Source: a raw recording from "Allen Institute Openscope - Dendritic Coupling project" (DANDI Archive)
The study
Awake head-fixed mice, free to run on a wheel, watch Gabor-patch sequences or natural movies while a dual-beam two-photon mesoscope records two depths of visual cortex at once. Mice are habituated to regular patterns, which are violated in later sessions. The project asks whether coupling between apical dendrites and somata depends on how well visual input matches predictions.

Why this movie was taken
It is one recording of many, not chosen for what it shows, with regular sequences and no violations. Male mouse 690226 (Cux2-CreERT2;Camk2a-tTA;Ai93, 142 days), primary visual cortex; GCaMP6f in layer 2/3 pyramidal neurons brightens when calcium rises with activity. Left: nominal 50 µm, aimed at apical dendrites (may include upper somata). Right: nominal 187 µm, aimed at cell bodies. A bright cell can ghost at the same spot in the other panel. Blank screen 0-9.8 s, then Gabor sequences to 50.1 s (four 0.3 s images, 0.3 s blank, every 1.5 s). Running speed is 0 throughout. 160 frames, about 0.32 s apart, each averaging three raw frames (9.5 Hz), so fast events blur. Authors motion-corrected and denoised; fixed contrast set separately per panel, gamma 0.7. Scale not recorded; view may be rotated or mirrored.

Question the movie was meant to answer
What activity appears at each depth during blank screen and regular sequences, and how do the two depths relate?

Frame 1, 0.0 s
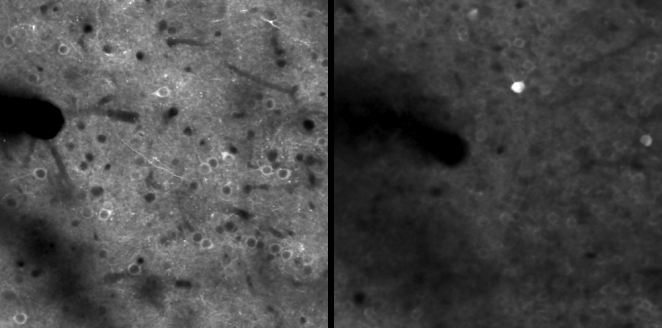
This is layer 2/3 of primary visual cortex in an awake mouse, sampled at two depths. Its pyramidal neurons receive feedforward input mainly on basal and proximal dendrites near the soma, while apical tufts nearer the surface collect much of the feedback from higher areas. Spikes and dendritic events let calcium in, and GCaMP6f reports it within tens to hundreds of milliseconds, decaying more slowly. The experiment asks how activity at the two depths relates, first under a blank screen, then during predictable Gabor sequences.

The shallow plane is a dense felt of labelled dendrites and axons, with a few processes traceable as thin lines. It also contains somata, seen as rings because the indicator largely stays out of the nucleus, so this plane is not purely dendritic. Unlabelled cells and blood vessels leave dark gaps, and a large vessel excludes signal at both depths. The deeper plane holds many faint rings and one brightly filled cell, which could be strongly active or, as is known for GCaMP overexpression, have indicator in its nucleus.

The screen is blank and the mouse is still. Most somata are dim, consistent with sparse firing, but one frame cannot separate activity from expression level.

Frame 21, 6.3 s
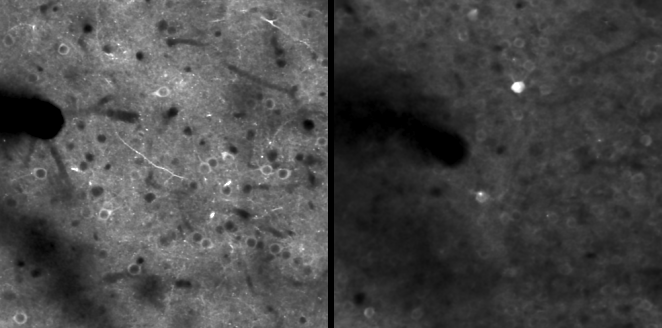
With the screen still blank and the mouse at rest, a few neurons produce spontaneous calcium transients, mostly at different moments. In the shallow plane, a long dendrite and its side branch light up from 0.9 s, peak at 1.3 s and fade, then light again from 4.7 s and peak at 5.0 s. A curved process and several short segments some distance away brighten with it both times, which suggests branches of one apical tuft, though synchronised neighbours are possible. Calcium entry along whole branches fits back-propagating spikes or a dendritic spike better than single-synapse input, but these frames cannot tell which.

Other units act separately: a shallow soma with a thick process flares at 2.2 s and is nearly back to baseline a second later, another shallow soma peaks at 2.8 s, and a thick branching dendrite is bright at 3.2–4.1 s.

The deep plane is quieter. One soma rises at 5.0 s, peaking at 5.4 s, and another brightens at 6.0–6.3 s, while one already bright at the start fades. A thin streak at 3.5 s, beneath the branching dendrite, is probably its ghost. No deep soma visibly repeats the tuft's two events, so its parent probably lies outside this plane. The very bright cell stays constant, favouring an indicator-filled or display-saturated cell over ongoing firing.

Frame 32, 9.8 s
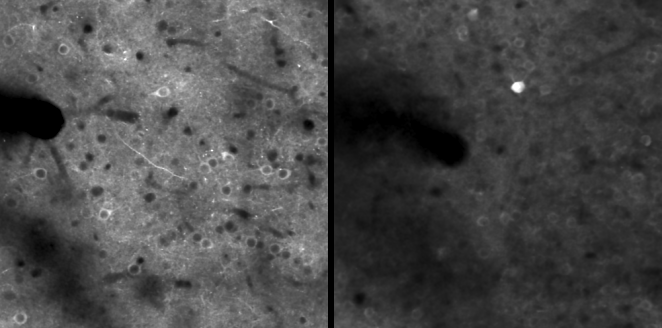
Spontaneous activity continues and then subsides, with the screen blank and the mouse still. The suspected tuft fires a third time, from 6.6 s with a peak at 6.9 s: the long dendrite, its side branch, the curved process and the distant segments brighten together and approach baseline by 7.6–7.9 s. This third joint event strengthens the case for one neuron's branches, probably carrying spike-driven calcium.

Other units take turns. Two short segments bright at 6.3 s are dim by 6.9 s, and a shallow soma flickers at 7.2–7.6 s. A branched shallow dendrite flares at 7.2 s and is still bright at 7.6 s. A deep soma below that dendrite's territory is already bright at 6.9 s and, like the dendrite, peaks at 7.2 s, falling faster afterwards. Their timing is compatible with a parent and its dendrite, but one shared event is weak evidence; the new deep speck beneath the dendrite's branch point is probably the dendrite's ghost. That soma also coincides with the tuft's third event, but it showed nothing at the first two.

From 8.2 s both depths are nearly quiet, apart from one faint deep soma. At 9.8 s a few shallow puncta and two deep somata begin to brighten. Because each frame averages about 0.3 s, the first image may already contribute, so their cause is open.

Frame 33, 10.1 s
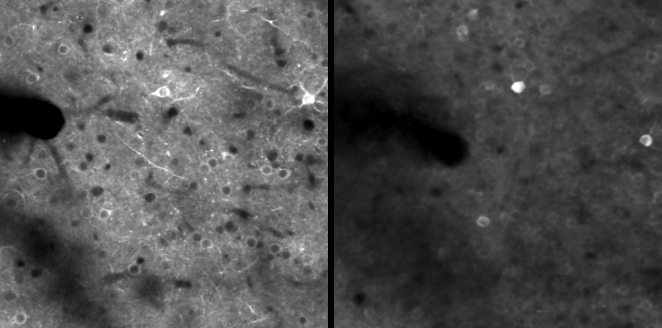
A coordinated burst appears at both depths within about 0.3 s of Gabor onset, unlike the mostly staggered spontaneous events, which fits a visually evoked onset response. In the shallow plane, a soma barely distinguishable at 9.8 s now shines with several dendrites radiating from it. Calcium rising in soma and branches together probably reflects a spike burst back-propagating into the dendrites, though the frame interval hides where it began. A pear-shaped soma also brightens, as do a dendrite beside it and several separate segments, which may belong to other responding cells.

In the deep plane, at least three faint rings brighten clearly, while most somata stay dim, so the response is sparse and probably reflects selective input. The brightest responding deep soma is laterally offset from the radiating shallow cell, so it is not simply its ghost. Simultaneity alone does not pair dendrites with deep somata, since a shared visual drive would also synchronise them. One onset cannot exclude coincidence; repeats are needed.

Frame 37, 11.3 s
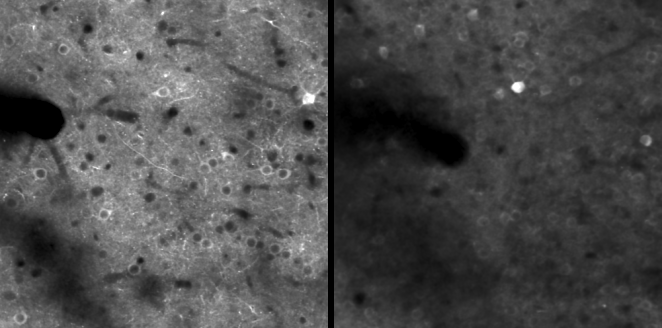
The onset response breaks into cells with different time courses, as expected if neurons prefer different images in the sequence. Two deep somata bright at 10.1 s are already dim by 10.4 s and near baseline by 10.7 s. The brightest deep responder peaks at 10.4 s, then decays over about a second, which resembles GCaMP6f decay after a brief burst.

The radiating shallow cell strengthens at 10.4 s and stays bright through 11.0 s, so it probably fired repeatedly or more strongly. By 11.3 s its dendrites have faded well below its soma, probably because thin processes, with more membrane per volume, clear calcium faster; display saturation hides some of the soma's decline. The pear-shaped soma fades from 10.1 s while the adjacent dendrite peaks later, so they may belong to different neurons. From 10.4 s, a second shallow neuron with long dendrites brightens, as do crooked branches beside the large vessel.

At 11.0 s, around the last image and the following blank, a shallow soma flares and several deep somata that were quiet at onset brighten. More deep somata follow at 11.3 s. The 11.0 s group fits a preference for late images, while the 11.3 s timing leaves open a delayed, blank-related or newly evoked response.

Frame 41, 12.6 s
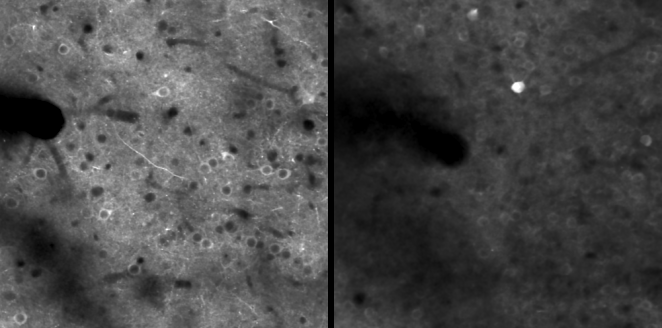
The second Gabor sequence recruits a partly different set of neurons, so the first onset burst is not simply repeated. The radiating shallow cell's soma holds level from 11.7 to 12.0 s instead of decaying, so it probably fired again weakly, though its dendrites stay dim. It then fades and by 12.6 s is only slightly brighter than its surroundings. The weaker second response could reflect adaptation, trial-to-trial variability or a response to the blank-to-Gabor transition, as could chance firing at the first onset.

In the deep plane, two somata peak at 11.7 s, one fading by 12.0 s and the other by 12.3 s, while a neighbour peaks later and stays bright longer. Their rise around sequence onset favours newly evoked activity, with differing image preferences or burst lengths probably setting the spread.

Shallow dendrites act on their own schedules: a curved process that is not part of the tuft flares at 11.7 s. At 12.6 s the suspected tuft's main dendrite begins to brighten while the deep plane is quieting. No deep soma visibly rises with it, so its parent remains unidentified.

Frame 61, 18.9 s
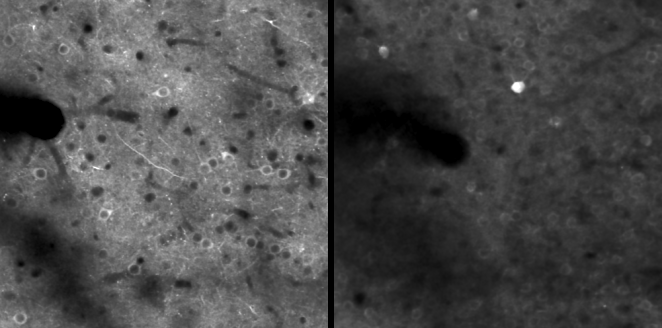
The suspected tuft stays active once the Gabors begin, but without a fixed place in the sequence. Its long dendrite, side branch, curved process and distant segments ignite together at 12.9 s and again, more strongly, at 13.6–13.9 s. They are near baseline by 14.8 s, then brighten at 15.8–16.1 s and more weakly at 17.3–17.6 s. Smaller events across the same branches support one neuron whose calcium rises throughout the tuft, probably scaling with spike number. Some of these events begin near an onset and one mid-sequence, and the tuft also fired under the blank screen, so visual drive is unproven.

In the deep plane, one soma is bright at 13.6 and 18.9 s, while its neighbour peaks at 15.1 s. Neither follows all the tuft events, so neither is a convincing parent.

Other units take turns. At 17.0 s a shallow soma peaks, and a short dendritic segment flares together with a deep soma close beneath it, a tentative pair. That deep soma and another below the vessel also brightened at 11.0 s, likewise around the last image and blank, a hint of sequence locking. The crooked branches beside the large vessel light at 15.1 s and more strongly at 18.6 s, while the radiating shallow cell fires at 18.0–18.3 s.

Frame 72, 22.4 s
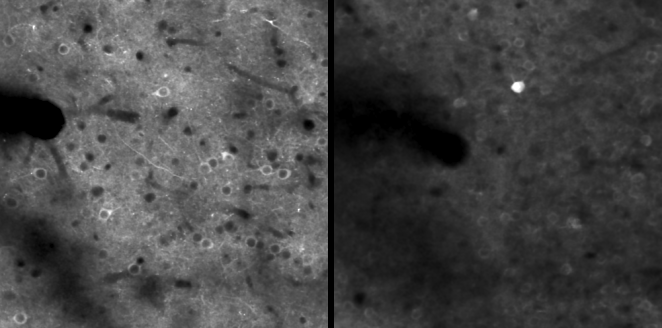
The suspected tuft fires again: at 19.5 s the long dendrite, its side branch and the distant segments light up together, then decline by 20.2 s and are near baseline by 20.8 s. This event begins about 0.7 s into a sequence, but earlier ones began near onsets, and the tuft stays dim at a similar phase at 21.1 s. Any visual drive is therefore unreliable.

The radiating shallow neuron fires just before, at 19.2 s, early in the same sequence, and the second long-branched shallow neuron brightens with it, as both did at the first onset.

At 20.8 s activity rises at both depths together. The crooked branches beside the large vessel, the same set that lit at 18.6 s, brighten as the tuft is fading, and several scattered deep somata flare in the same frame. The vessel-side branches are mostly spent by 22.4 s. Their independence from the tuft suggests a different neuron or neurons, while shared drive could explain the joint rise.

The deep plane offers no partner for the tuft: the soma bright at 18.9 s is already dim at the tuft's strong event, further weakening it as the parent. A soma near the vessel flares separately at 19.9–20.2 s, and others at 22.1–22.4 s.

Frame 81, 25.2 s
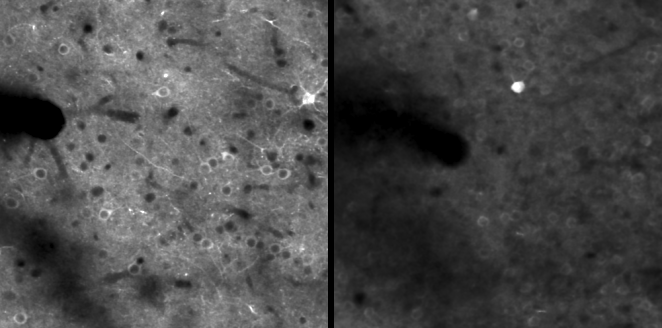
A shallow neuron with dendrites radiating from its soma, probably the same cell that responded at the first Gabor onset, fires strongly. After a weaker rise at 23.6 s, about 0.3 s into the previous sequence, it is dim by 24.6 s, then by 25.2 s its soma and branches are all bright. A sequence begins at about 24.8 s, so both rises fit an early-sequence response that varies in strength. Calcium filling soma and dendrites together again fits a spike burst invading the branches.

Other shallow processes join in. The second shallow neuron with long dendrites brightens too, as it did with this cell at 10.4 and 19.2 s, so the two probably share drive. A cluster of short segments also lights, and a deep soma beneath it brightens modestly. Its ring shape argues against a simple ghost, and both were active at the first onset as well. The segments also brightened at 19.2 s without that soma, so the pairing stays tentative.

Before this, activity is sparse and staggered: the vessel-side branches light again at 23.0 s around the blank, a deep soma pair flares around 24.0–24.3 s, and a shallow soma brightens at 24.3–24.6 s. All have faded by 25.2 s.

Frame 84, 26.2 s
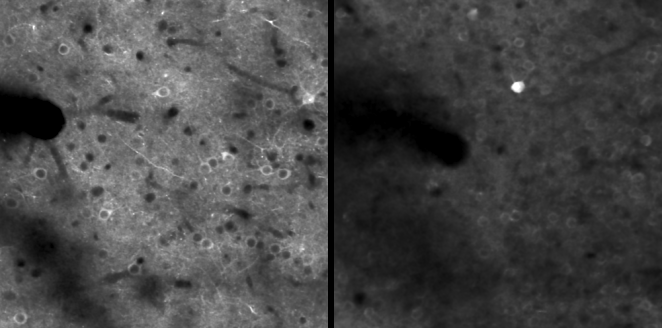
The radiating shallow neuron's response winds down without a visible second burst. Its soma and branches stay bright at 25.5 s, then decline. By 26.2 s the dendrites have faded more than the soma, repeating the pattern of its first response and supporting faster calcium clearance in thin processes. The fade spans the later images of the sequence, so whatever drove the cell was probably limited to the early part.

The short shallow segments and the deep ring beneath them have both dimmed by 25.8 s, the deep ring sooner. Their similar time course keeps the pairing possible, but joint events within a broad co-activation are weak evidence.

Other units peak later: short segments near the radiating cell are brightest at 25.5 s, as is a small deep structure above the vessel, which is gone by 26.2 s. A deep soma below the vessel's tip brightens at 25.8–26.2 s, around the last image and blank. It is not the cell that flared at 20.2 s, which lies on the vessel's other side. It did brighten at 11.0 and weakly at 17.0 s, and the deep soma beneath the short segment active at 17.0 s brightens with it again. Repeats at the same point in the sequence favour locking to the late images or the blank.

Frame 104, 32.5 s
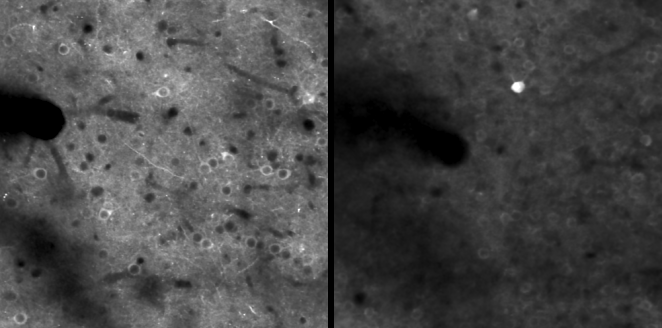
The radiating shallow neuron now fires in one sequence after another. Its soma rises at 26.8 s, falls by 27.1 s, and is bright again with its branches at 28.0–28.4 s and 29.6 s, each within about 0.2–0.6 s of an onset. A fourth rise begins at 30.6 s, in the blank, and peaks at 30.9 s as the next sequence starts. This run favours visual drive with variable strength. The soma stays partly bright between rises because each new burst arrives before the previous calcium signal has decayed. The suspected tuft gives only a weak event at 26.5 s.

Two adjacent deep somata brighten at 28.4 s and dim by 29.3 s. They sit to one side of the radiating cell, so they are neighbours active in the same window rather than its ghost.

Short shallow segments flare at 29.3 s. At 30.6–30.9 s several deep somata flare together, two of them strongly, while a horizontal shallow segment lights in the same frames. The segment is laterally offset from each, so shared drive is as likely as a pairing. Another deep soma follows at 31.5 s. By 32.5 s the deep plane is quiet.

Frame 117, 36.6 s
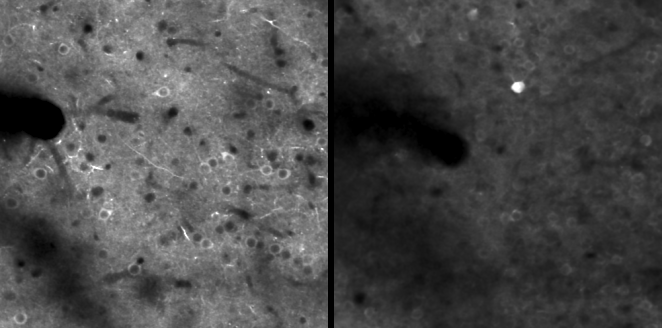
Several shallow groups become active in turn, some with matching deep activity. The radiating neuron fires again at 32.8 s, about 0.5 s into a sequence, continuing its early-sequence pattern. A deep soma flares alone at 33.1 s.

At 33.4–33.7 s, around the last image and blank, a short segment of dendrite flares together with a horizontal segment near the large vessel. The short segment lights again at 35.0 s, now with the deep soma close beneath it, and at 36.6 s with that soma, the horizontal segment and the crooked vessel-side branches. All these events, like the joint one at 17.0 s, fall at the end of a sequence. The segment and soma may be dendrite and cell body, but the soma missed 33.7 s and brightened without the segment at 11.0 s, so a shared late-sequence drive explains them as well. The vessel-side branches often light late too, though 15.1 and 20.8 s were earlier.

At 35.3 s, near an onset, the suspected tuft fires: its long dendrite, side branch, curved process and distant segments brighten together, peak at 35.6 s and are nearly spent by 35.9 s. Calcium throughout the branches fits a back-propagated or regenerative event. The deep soma near the dendrite's lower end is already fading by then, so it is not a likely parent.

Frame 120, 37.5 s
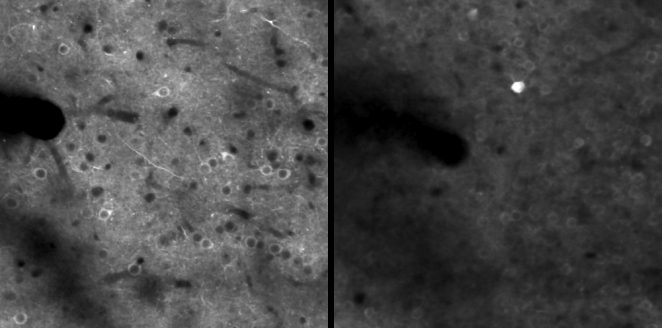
The neurons behind the vessel-side burst are now clearing their calcium, with no visible second burst. The crooked branches beside the large vessel are already clearly dimmer at 36.9 s and close to baseline by 37.2 s. The horizontal segment and the short distant segment fade more slowly, leaving a weak remnant at 37.5 s. Finer branches probably clear calcium sooner, though they may also have started from a smaller rise. The parallel decline of the two segments fits one neuron or a co-activated group, but similar indicator kinetics would produce it too.

A deep ring close beneath the short segment, bright at 36.6 s, also fades by 37.2 s. Its different shape and slight offset argue against a ghost. The two also flared together at 17.0 and 35.0 s, which makes it a better candidate partner than any other here, but the segment flared without it at 33.7 s, so shared late-sequence drive remains as likely.

A sequence starts near 36.8 s, yet neither depth shows a broad response. One small deep structure above the very bright cell flares at 36.9 s and is gone by 37.5 s, too close to onset to call visually driven.

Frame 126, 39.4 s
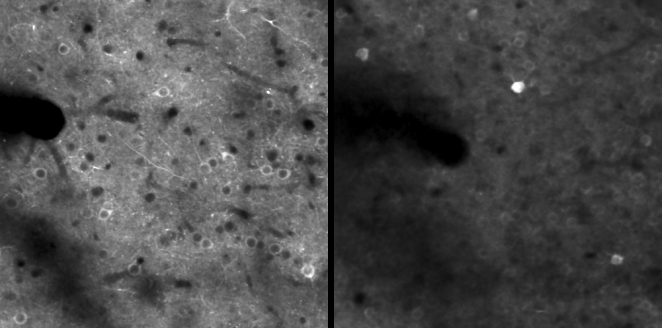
Activity passes from brief shallow dendritic events to a small, staggered set of responders at both depths. The crooked vessel-side branches flare again at 38.1 s, in the blank, weaker than at 36.6 s and strongest in two short segments, and are fading by 38.4 s. A smaller event in part of the same group fits the same neuron or neurons with less calcium. The timing adds to a late-sequence bias.

By 38.8 s, about half a second into the next sequence, a forked shallow dendrite is bright, mainly along its long branch. It dips at 39.1 s and brightens again by 39.4 s, so it was active twice. Calcium along the whole visible branch fits a back-propagating burst or dendritic spike rather than one local input.

Three deep somata are bright by 39.1 s. One peaks then and falls quickly, while another peaks at 39.4 s, late in the sequence. A shallow soma starts rising at 39.1 s and is bright all around its nucleus at 39.4 s; the nearest active deep soma is offset, so neither is simply the other's ghost. That shallow soma also flared at 11.0 s, equally late in a sequence, a hint of image preference. None of the active deep somata pairs clearly with the forked dendrite.

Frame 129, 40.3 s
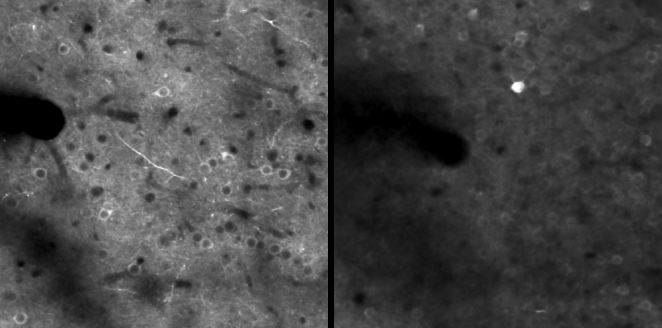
The suspected tuft fires again, about five seconds after its previous joint event. It is still dim at 40.0 s; by 40.3 s, about half a second into the next sequence, the long dendrite, the side branch, the curved process and the distant short segments are lit together. This repeated grouping further supports one neuron, probably with spike-driven calcium throughout its branches. The timing is mid-sequence, unlike the onset-near events at 12.9 and 35.3 s, and many sequences evoke nothing. No deep soma clearly starts with the tuft.

The previous responders clear quickly: the shallow soma drops sharply by 39.7 s and is mostly cleared at 40.0 s. The two deep somata strongest at 39.1–39.4 s also fade by 39.7–40.0 s, which fits brief bursts followed by indicator decay.

The forked dendrite peaks again at 39.7 s, more strongly than at 38.8 s, then fades along both branches by 40.3 s, so they behave as one unit. At 40.0 s, early in the new sequence, a deep soma above the very bright cell flares as the fork is fading. That soma also peaked at 11.7 and 20.8 s, again early in a sequence, so image-driven firing is more likely than a link to the fork.

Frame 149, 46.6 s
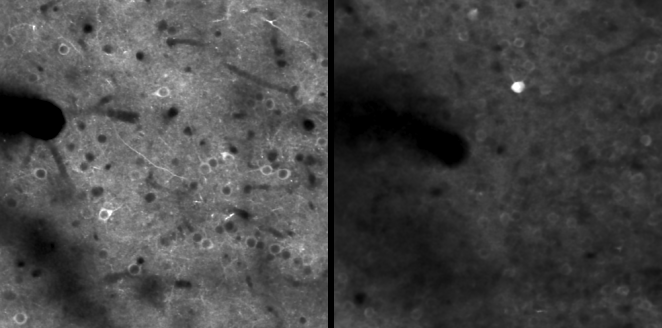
The suspected tuft produces some of its strongest events here. After its previous event peaks at 40.7 s and fades, calcium rises from 42.9 s in the long dendrite, its side branch, the curved process and the distant segments, peaking at 43.5 s. It falls by 44.1 s, then all the branches brighten again at 44.4 s, just after the next onset, before returning to near baseline by 45.7 s. The second peak is a new burst rather than persistence, weaker than the first in the curved process but as strong in the main dendrite. Events at about 0.7 and 0.1 s into successive sequences argue against one preferred image. No deep soma rises with it at 43.5 s; one above the very bright cell brightens around 44.4 s, making it a poor parent.

The radiating shallow neuron fires moderately at 43.2 s, early in the same sequence, and weakly at 44.8 s.

The crooked vessel-side branches light at 42.5 s and more weakly at 45.7 s, both around the blank. With 18.6, 36.6 and 38.1 s, this suggests a late-sequence bias, though 15.1, 20.8 and a weak 41.9 s event are exceptions. At 46.0–46.6 s a shallow soma and a few short segments brighten locally, while the deep plane is nearly quiet.

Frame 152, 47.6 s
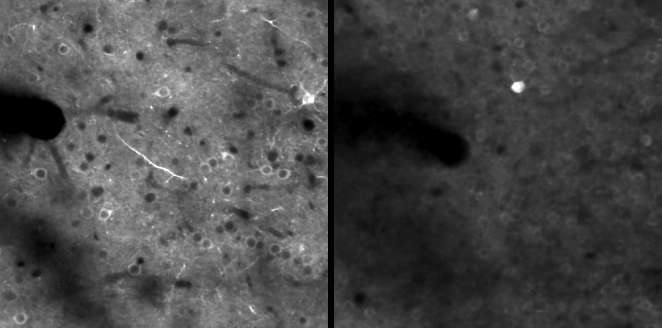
Another group of shallow neurons becomes active around the start of a sequence, at about 47.3 s. The neuron with radiating dendrites, probably the one from 10.1, 25.2 and 28.4 s, shows no clear rise at 47.3 s but is bright in soma and branches by 47.6 s. It has now risen within about 0.7 s of onset in many sequences, strengthening the case for visual drive that varies in strength. Calcium throughout the cell again fits a spike burst invading the dendrites. The second long-branched shallow neuron brightens with it, as at several earlier events.

The suspected tuft fires too. Its long dendrite is already brighter at 47.3 s and stronger at 47.6 s, when its side branch and distant segments are also lit, while the curved process hardly changes. The early start is difficult to credit to the new images, so it may be spontaneous or begin in the blank. A small cluster of fine processes also brightens from 47.3 s.

Meanwhile the short segments and shallow soma active at 46.6 s are fading by 47.0 s. The deep plane shows only faint changes, so neither responder has a clear deep partner here.

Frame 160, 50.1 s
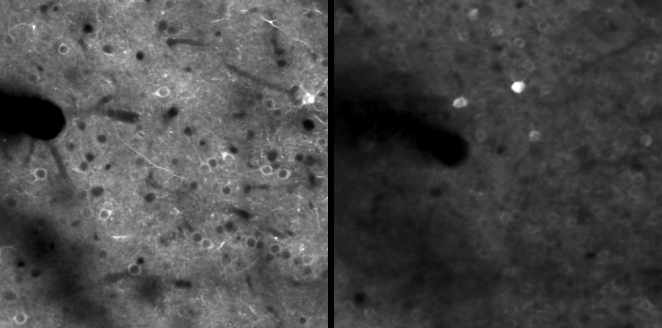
The radiating shallow neuron finishes one response and then fires again, the second time late in a sequence. Its soma peaks around 47.9 s and has fallen sharply by 48.5 s. It rises slightly at 49.2 s, about 0.4 s into the next sequence, then lights up with its branches at 50.1 s, near that sequence's end. The late event shows that early images are not its only trigger, whether the burst is spontaneous or variably driven.

The suspected tuft's main dendrite fades by 47.9 s without visibly joining the later event, so the tuft and the radiating cell are probably separate neurons. A horizontal segment and short segments also flare at 50.1 s; the horizontal one is probably that seen at 30.9 s.

In the deep plane, a soma beside the vessel's tip brightens at 48.5–48.8 s, around the blank and next onset. It is neither the cell that flared at 20.2 s nor the one at 26.2 s, so it shows no phase preference by itself. At 50.1 s two other deep somata flare. One, visible as a faint ring at 49.8 s, is the cell from 20.2 s, late in a sequence both times. Both lie far from the radiating cell, so neither is its ghost, and synchrony alone does not link them.

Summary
Layer 2/3 pyramidal neurons integrate feedforward input mainly near the soma and much feedback input on apical tufts. GCaMP6f reports the calcium that spikes and dendritic events let in. In this resting mouse, activity was sparse at both depths. Under the blank screen, a suspected apical tuft lit along its branches, peaking at 1.3, 5.0 and 6.9 s, while a few somata flared separately. At 10.1 s, just after Gabor onset, cells at both depths brightened together, including a shallow neuron with radiating dendrites. Later sequences recruited small, changing subsets, yet many of these cells fired at a preferred point in the 1.5 s cycle. The tuft fired again about ten times, for example at 13.6, 19.5, 35.6, 43.5, 44.4 and 47.6 s. The radiating neuron, probably the same cell each time, fired in many sequences, including 18.3, 25.2, four times between 26.8 and 30.9 s, 32.8, 47.6 and 50.1 s. Most events faded within about a second; longer ones were usually repeated bursts.

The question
Partly. Under the blank, dendritic and somatic transients occurred at both depths (0.9–8.2 s). The first onset gave the broadest joint response (10.1 s), and another session of this mouse, when it was running, began with a similar burst. Later responses were sparse and variable but still locked to the sequence: event times clustered at the 1.5 s period about twice as tightly as chance in repeatedly active deep somata and about 1.5 times in shallow structures, with no such rhythm in a natural-movie recording of the same mouse. So the Gabors drove part of the activity at both depths. How the depths relate is not settled. The tuft had no consistent deep partner. The best candidate pair, a short shallow segment and a deep soma beneath it, flared together at 17.0, 35.0 and 36.6 s, but the segment fired alone at 33.7 s and the soma at 11.0 s; both favour the sequence's end, so shared drive can mimic coupling. Shallow somata contribute much of the shallow signal, and parent cells may lie outside the deep plane. In high-resolution recordings from this mouse line, only about 40% of single spikes were detected (PMC8060029), so a dim cell may not be silent. With no violations, prediction dependence is untested.

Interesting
First, cells divided the sequence between them. The radiating neuron's rises mostly fell 0.2–0.7 s after onset, and several deep somata fired only at 1.0–1.3 s, around the last image and blank (for example 11.0, 17.0, 25.8 and 35.0 s). This could reflect image preference or a response to the sequence's end. Confidence is good for locking and low for the cause. Shuffled image order and varied blank length would separate them.

Second, the tuft fired at many phases, from just after onset (12.9, 44.4 s) to mid-sequence (13.6, 19.5, 43.5 s), and under the blank, so no image preference is supported. Its scattered branches usually rose together with varying strength, probably one neuron with calcium scaling with spike number. Confidence is moderate for one neuron and low for scaling. In layer 5 of visual cortex, almost all tuft events also appear at the soma (PMC6974354); whether this layer 2/3 tuft behaves likewise needs its soma found by volumetric reconstruction.

Third, the radiating neuron's dendrites faded before its soma, most clearly at 11.3 and 26.2 s. Soma signals also decay more slowly than dendrites in layer 5 (PMC6974354). Thin processes may clear calcium faster because they have more membrane per volume, though display saturation and different starting amplitudes contribute. Fitting decays in raw fluorescence against branch diameter would test it.

